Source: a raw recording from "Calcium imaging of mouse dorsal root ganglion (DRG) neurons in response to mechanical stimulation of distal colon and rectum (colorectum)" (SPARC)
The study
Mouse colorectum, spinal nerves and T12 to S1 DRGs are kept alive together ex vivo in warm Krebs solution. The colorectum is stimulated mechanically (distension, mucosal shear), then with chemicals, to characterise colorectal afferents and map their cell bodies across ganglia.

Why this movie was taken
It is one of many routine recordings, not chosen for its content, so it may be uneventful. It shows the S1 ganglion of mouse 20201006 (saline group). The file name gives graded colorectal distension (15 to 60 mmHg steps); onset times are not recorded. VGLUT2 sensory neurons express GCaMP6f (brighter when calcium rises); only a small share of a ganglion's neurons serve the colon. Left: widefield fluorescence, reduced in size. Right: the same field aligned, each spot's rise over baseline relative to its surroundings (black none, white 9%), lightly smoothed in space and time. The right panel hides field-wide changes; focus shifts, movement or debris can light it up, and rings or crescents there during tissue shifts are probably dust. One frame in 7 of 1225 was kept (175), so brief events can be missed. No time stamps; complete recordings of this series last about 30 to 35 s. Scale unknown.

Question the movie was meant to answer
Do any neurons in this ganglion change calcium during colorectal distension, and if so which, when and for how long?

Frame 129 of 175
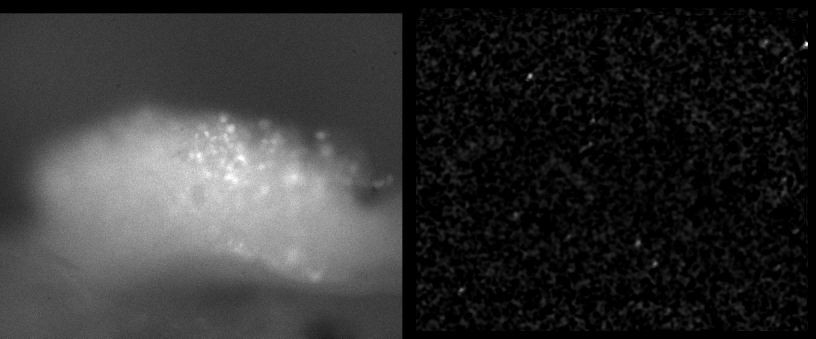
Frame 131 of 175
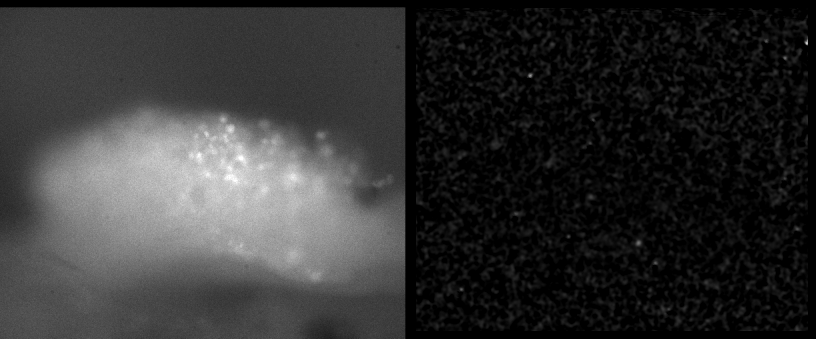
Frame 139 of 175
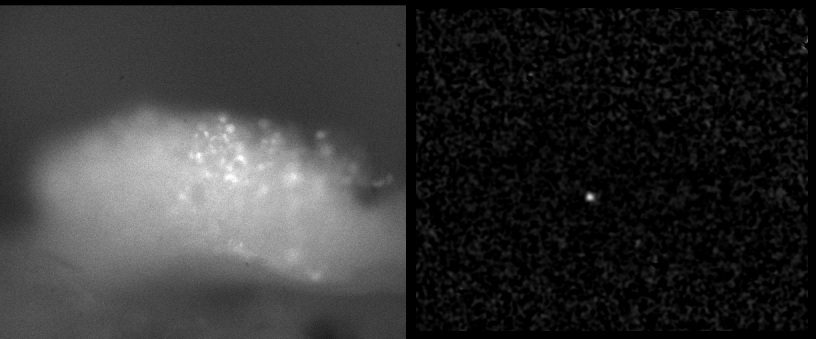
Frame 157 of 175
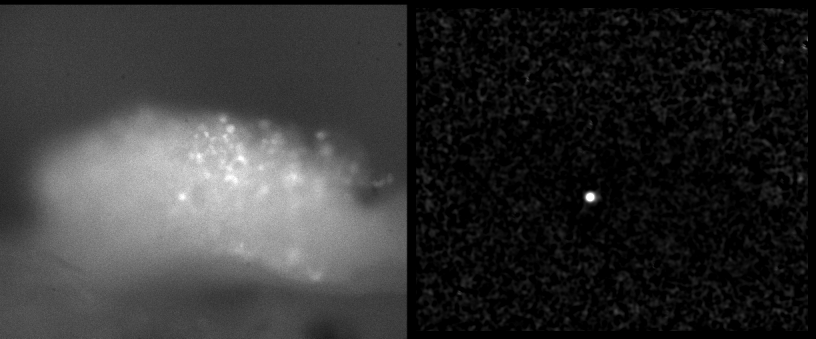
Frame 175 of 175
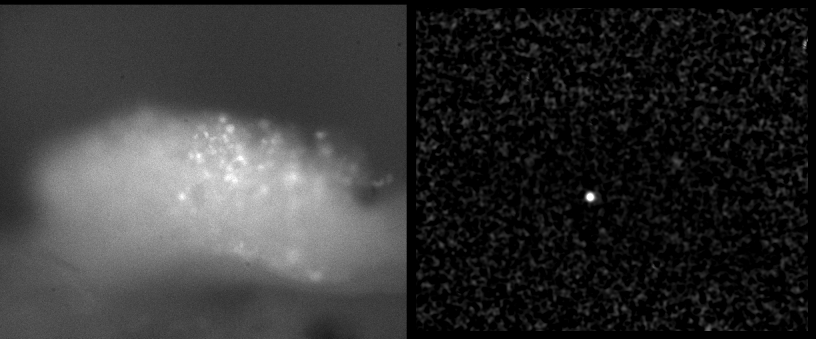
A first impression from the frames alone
One strong, long calcium response starts after the strongest pull is released, not during it. Seen: a soma barely visible before becomes a distinct bright spot by frame 139, reaches the 9% ceiling by about 145 and stays there to frame 175, while the ganglion is nearly still and dust specks are dark. By the notes, it begins about 0.8 s after the last release and its fluorescence peaks almost 20% above baseline, then eases to about 16%. Established: even slow unmyelinated fibres conduct at a few tenths of a metre per second or more, so a few centimetres of nerve should account for roughly a tenth of a second, not 0.8 s. Inference: the delay needs a process at the ending, in the nerve or in the soma. Candidates are a release-sensitive or after-discharging high-threshold afferent, a mediator released by strong distension, ectopic firing of an axon or soma tugged by the pull, input from another tissue, coincidental spontaneous firing, or calcium overload. It occurs once, so cause is open.

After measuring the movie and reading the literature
Nerve cell lights up around final bowel release
One nerve cell in a mouse ganglion brightened strongly and stayed bright just after the last and strongest bowel stretch ended, but this happened after only one of four releases, a faint brightening came just before, and a neighbouring cell flickers without regard to the stretches, so a response to letting go is not shown.

The test that would tie this event to bowel release, repeated strong releases with logged pressure, cannot be run on these files, and the nearest available test is negative: the cell does nothing after the three weaker releases. What follows is one event in one cell.

That event is real. A cell body in the S1 ganglion, almost invisible before, is flat to within about 0.7% for 126 frames, climbs from frame 135, reaches 16% above its surroundings by 145 and 20% by 157, and remains at 16-17% when recording stops. It is compact, fixed to the tissue, visible frame by frame in the deposited image, and grows while the ganglion is nearly still. Dust, focus, averaging and misalignment are poor explanations.

Tissue displacement shows four holds, the last ending at about frame 130. With the published 5-second steps the steep rise starts about a second after release begins; this time scale is inferred.

A small precursor at frames 127-132, about a tenth of the final size, blurs that timing. None of 444 other sites matches it at those frames and 3 of 444 do in any earlier window; none of the seven earlier step edges produces one. It fades before the main rise. But most of it falls at 130-132, with release already under way, and the part before movement is weak alone (p about 0.04). So a start during the hold is suggested, not shown.

Another recording of the same ganglion contains a cell that flickers in holds and gaps alike, and a second that appears to begin rising before the fourth step, though movement clouds its start. A random onset would follow one of four releases this closely about 11% of the time. Coincidental spontaneous or ectopic firing is my leading explanation, at about 45%, with the reservation that the main rise is larger and longer than any spontaneous burst seen. A late-recruited, after-discharging high-threshold afferent is next (27%), then a true release response (15%).

The sustained rise repeats in none of four other distension movies, where this cell may be out of focus. One L6 soma in another mouse shows 2-5% mean transients after two of four releases and little after the others; it keeps the release idea alive without establishing it.

The nearest paper opened, PMC6513768, describes colorectal neurons, S1 included, by their responses to distension and shear. The passages read there and in PMC7991386 describe no release response. What remains as new is a single unexplained event. Cause, mechanism and target are untested.

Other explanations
1. Late-recruited high-threshold afferent that begins near the end of the 60 mmHg hold and after-discharges (about 27%). For: precursor at 127-132, only with the strongest step. Against: silent for the first 20 frames of that hold; the signal returns to baseline at 133-134; the strictly pre-release part is weak.

2. True release response or slow mediator after strong distension (about 15%). For: steep rise follows release; most of the precursor is at 130-132, when release is already under way, so it could itself be the first response; an L6 soma in another mouse has transients after 2 of 4 releases. Against: 0 of 3 earlier releases; the L6 cell misses 2 of 4 and keeps firing, so may be spontaneous.

3. Traction on nerve, axon or soma (about 7%). For: the largest tissue movement is at this step. Against: the onset of the same step, an equally large shift, gives nothing (0.010), and the ramp occurs when tissue is nearly still.

4. Calcium overload of a failing cell (about 5%). For: plateau for 8 s with little decay. Against: it eases from 20% to 16-17%; recovery was not filmed.

5. Artefact (below 1% for the main rise). Dust, focus and misalignment do not fit a round spot fixed to tissue that grows while still. For the small precursor a motion artefact is unlikely, not excluded.

Conduction: the reader's arithmetic is sound, but it requires a delaying process only if the event was caused by the release.

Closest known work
Nearest: PMC6513768 (opened in passages). Same: same laboratory and kind of preparation, GCaMP6f somata during graded distension, S1 included (8.3% of 791 neurons); transients sum above 0.5 Hz and single spikes blur above 4 Hz, so a smooth plateau fits sustained firing. Differs: responses are described to the steps, not after release. Left as new: one sustained rise after the last release, cause unknown.

PMC7991386 (opened in passages): source method; same difference.

PMC3791392 (opened in passages): stretch-activated calcium transients in mouse colon afferent endings; no release response in the passages read.

PMC13254814 (opened in passages): mouse bladder afferent classes with drained pressure steps; no off-response class in the passages read.

PMC5298880 (opened in passages): spontaneous firing in 24 of 28 excised human rectal nerves; supports ongoing activity ex vivo, but multiunit and human.

PMC11017743 (opened in passages): spontaneous DRG calcium activity in inflamed mice in vivo, silenced by nerve block; same kind of event, other condition.

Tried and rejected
Projection, averaging, excerpting: the main rise is in the deposited left panel, frame by frame, without averaging or the right-panel processing, so these did not create it. One frame in 7 was kept, so single spikes and the exact onset can be missed, and a brief earlier response cannot be excluded. The right panel is smoothed in time, so precursor timing was taken from the left panel; it needs averaging of 6 frames.

Went against my reading: most of the precursor is at or after release; the main rise is unlike the spontaneous bursts in size and length; the L6 look-alike keeps release firing possible.

Failed steps: first peak maps were dominated by border and dust motion, replaced by motion regression and same-shift comparisons. Numerical registration of the three recordings failed. The L5 movie has stacked panels and was first split wrongly; rechecked. The detector finds the main soma, so it has power for events this large in focus. Spots tracking steps in the two L6 movies could not be separated from motion. Ten searches gave no release response of colorectal afferent somata in titles and openings; this is not proof of absence.

